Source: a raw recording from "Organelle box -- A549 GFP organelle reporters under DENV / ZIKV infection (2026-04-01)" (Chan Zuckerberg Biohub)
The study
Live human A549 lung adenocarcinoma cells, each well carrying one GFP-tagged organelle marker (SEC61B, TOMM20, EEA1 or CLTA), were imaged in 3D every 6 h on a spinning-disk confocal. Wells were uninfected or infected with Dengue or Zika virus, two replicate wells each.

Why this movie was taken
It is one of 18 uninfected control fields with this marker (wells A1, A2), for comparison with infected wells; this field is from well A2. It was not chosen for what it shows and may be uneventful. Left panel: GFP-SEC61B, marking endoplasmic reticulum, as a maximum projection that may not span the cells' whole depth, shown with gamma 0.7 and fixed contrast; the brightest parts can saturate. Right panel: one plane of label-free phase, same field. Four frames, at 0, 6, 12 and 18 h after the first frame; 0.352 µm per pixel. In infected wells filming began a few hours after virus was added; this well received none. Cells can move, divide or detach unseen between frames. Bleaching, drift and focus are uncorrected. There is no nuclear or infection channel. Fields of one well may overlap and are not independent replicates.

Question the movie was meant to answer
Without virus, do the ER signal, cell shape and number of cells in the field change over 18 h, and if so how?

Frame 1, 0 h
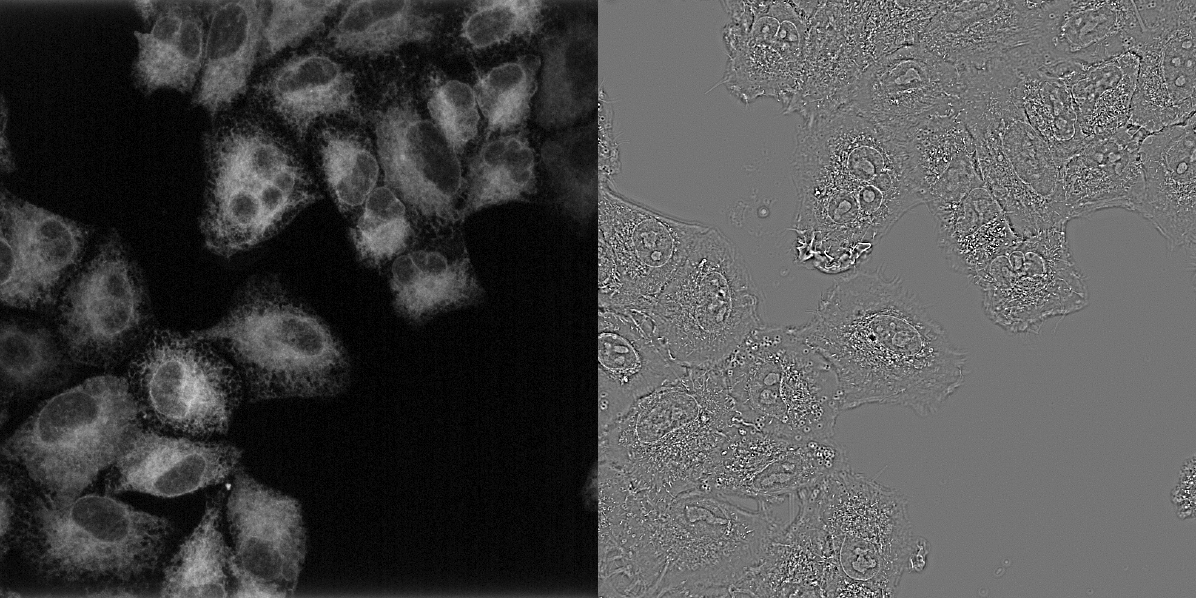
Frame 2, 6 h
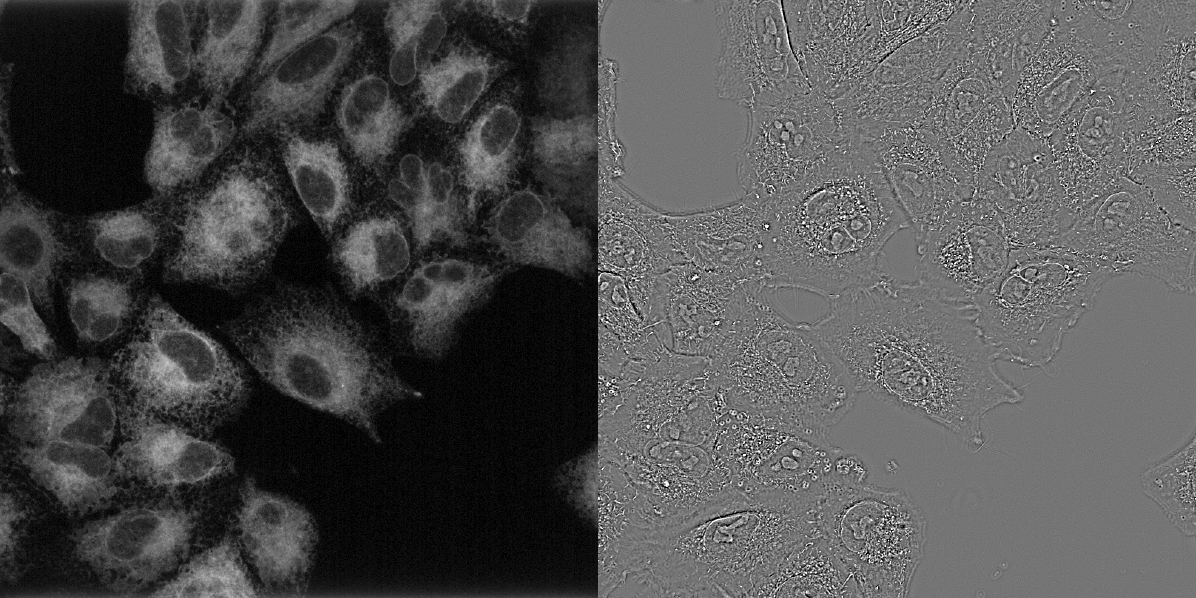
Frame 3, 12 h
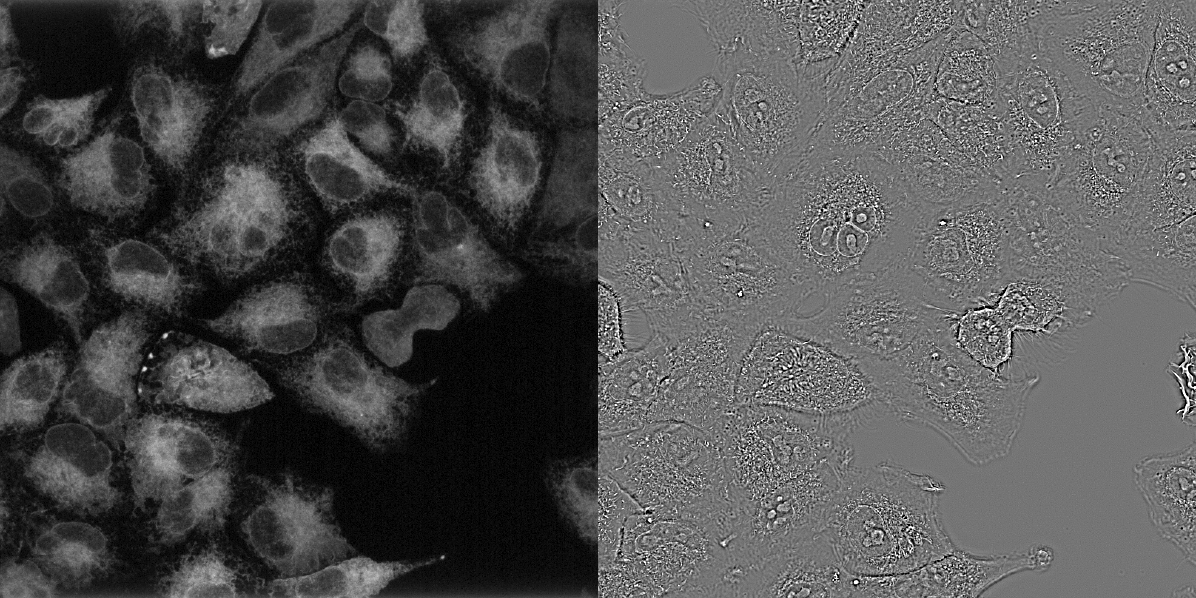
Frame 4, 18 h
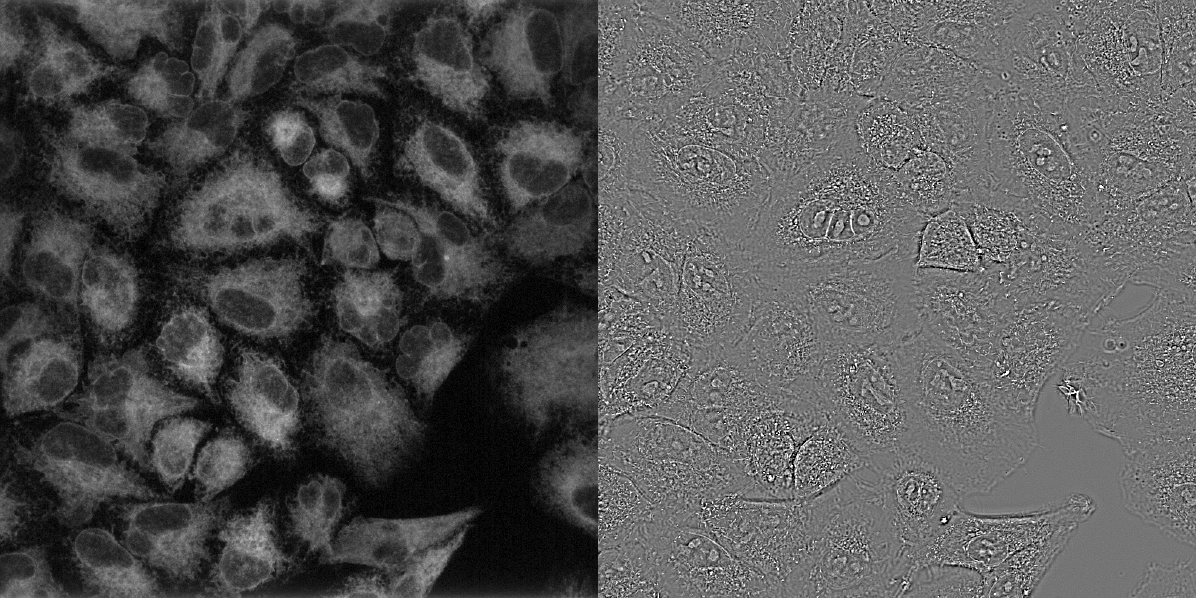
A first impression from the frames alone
Coarse, swirled ER fills the place where the nucleus should be, in a cell that is still flat. Seen: SEC61B forms thick, bright, curved strands in the cell centre, with no closed nuclear outline. Phase shows a sharp-edged polygon rather than a sphere, and no nucleus. The cell in cytokinesis in the same frame has smooth SEC61B, so these are two different ER states without a nuclear outline. Known: the nuclear envelope is absorbed into the ER at mitotic entry. Inference: the strands may be torn or folded envelope and ER sheets caught just after envelope breakdown and before full rounding. A deeply folded intact envelope or early death is less likely but possible. It is a brief state seen once.

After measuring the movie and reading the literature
Swirled ER in a cell probably entering division
One uninfected lung cancer cell that was pulling in its edges has lost its nuclear outline and shows coarse ER strands in its centre, most likely ordinary early cell division, and one close match and one looser match appear in another field of the same well.

The deciding tests could not be run: there is no DNA marker, z-stack or faster imaging. One test I could run gave nothing in the target cell (below).

The first reader saw a real thing, in one cell at one time. At 12 h a cell in the lower sheet has no dark nucleus in the ER channel. Its centre reads 112 grey levels, where five of five interphase nuclei measured in that frame read 47-56, and coarse curved strands fill it. The cell nearest its place 6 h earlier, its likely precursor, had an ordinary oval nucleus. The cytokinetic cell in the same frame is smoother, and so is this cell's own cytoplasm. The signal is not saturated. The texture alone is not unusual: many places in the movies score higher.

The reader did not mention the best clue. In phase the same region shows short, fanned bars and no nucleoli. I read these as condensed chromosomes, which is inference. The cell is also less flat than described: its ER footprint is about 839 µm², against 1338 µm² for the likely precursor. It looks like a cell retracting at mitotic entry and not yet round.

It has company, though little. Another field of the same well holds one close match at 18 h and a looser one at 0 h, whose dark patches are partly rimmed. A rounded cell in the other control well shows strands between dark patches. If chromosomes exclude ER, ER should be dimmer where the phase bars are. That held in three of five cells tested, weakly (1.5-2.5 sd), and failed in the target and in its closest match. A finer-scale version showed no inverse relation in any of four cells. The maximum projection could place ER from above or below into the centre, and in one rounded cell elsewhere it does hide a nucleus that phase appears to show.

The best explanation is still prometaphase or the minutes around envelope breakdown (about 80%). Whether the strands are torn envelope or ER sheets is untested. A hidden nucleus, a folded envelope and early death remain possible but less likely. No corpse lies at its place at 18 h, and the local group goes from about four cells to six by eye, but I could not identify daughters.

The record has no paper and does not describe this. The nearest work opened already shows Sec61β ER around the spindle and wrapping misaligned chromosomes; other papers describe prometaphase ER remodelling and persisting envelope remnants. What is left is a new example, in A549 cells, of what is probably a known state. Its practical use is small: such ER occurs in uninfected cells, so seeing it in an infected well is not by itself a viral effect.

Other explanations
1. Dense ER lying over a hidden interphase nucleus in a maximum projection (about 8%). For: it does happen here. In ZIKV2_0 frame 2 a rounded bright cell shows no nucleus in GFP, while phase shows an oval nucleus-like rim. Against: in the target phase shows no such rim and no nucleoli, only bars. One phase plane could miss them.
2. Intact but deeply folded interphase envelope (about 5%). For: many A549 nuclei here are lobed. Against: those keep dark lobes with rims and usually phase nucleoli. The looser match (uninfected2_8, 0 h) does have partly rimmed dark patches, so this rival is stronger there.
3. Early death or stress (about 5%). For: retraction, bright marginal spots. Against: no blebs or debris around it in phase, and no corpse at its place at 18 h; the local group goes from about four cells to six by eye. Migration and unseen detachment are not excluded, and small debris exists elsewhere in the field.
4. Telophase/G1 re-formation (about 2%). Against: one undivided body, no paired nuclei.
Within mitosis, late prometaphase or early anaphase cannot be separated from just-after-breakdown: bars lie above and below a central ER band here and more clearly in uninfected2_8 frame 4.
Fate unresolved. Candidate daughters are the cells at (190,345) and (275,390), or the fresh pair at (175,450) and (225,460). Integrated GFP goes against the first pair (sum about 2338 against 1542 for the target); the second pair was not cleanly segmented.

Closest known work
Nearest, opened: PMC9066052 (passages read): human RPE-1, HeLa and DLD-1 cells with tagged Sec61β; the envelope breaks down, ER surrounds a spindle exclusion zone, and misaligned chromosomes outside it are wrapped in layers of ER. Same: Sec61β membrane around mitotic chromosomes. Differs: chromosomes labelled, misalignment often induced, other cell lines. What is left as new is only an unlabelled, single-time example in partly retracted A549 cells.
PMC13337110 (passages read): ER remodels in prometaphase, tubular near centrosomes and flatter away from them; mainly HeLa, RTN4 focus.
PMC6634967 (passages read) and PMC13258745 (passages read): an actomyosin network stays on envelope remnants after breakdown, 10-15 min in the second paper; formed in U2OS and RPE1, not in HeLa. Makes remnants plausible; no Sec61β swirls in the passages read.
PMC5778756 (passages read): flattened human mitotic cells; about microtubules.
Tried but not open: PMC3386207, PMC3745822. Beaudouin 2002 (microtubule-driven lamina tearing) seen only as a reference in a check.

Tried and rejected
Texture ranking over cell interiors in 24 frames was not specific; the top hits were mostly other structures. Fine-scale GFP-phase correlation was near zero or positive in four of four cells (0.10, -0.02, 0.11, 0.21), not the inverse relation my reading would favour. The coarser test was inverse in three of five cells and null in the target and its closest match. Watershed areas leaked for several cells and those were not used. Daughter assignment was inconclusive. Cross-correlation of the main field with uninfected2_8 peaked only at zero shift (0.08, likely fixed pattern), so it gave no sign that the repeats are the same field. A blind count of nucleus-less cells was not made; repeats were found by eye.

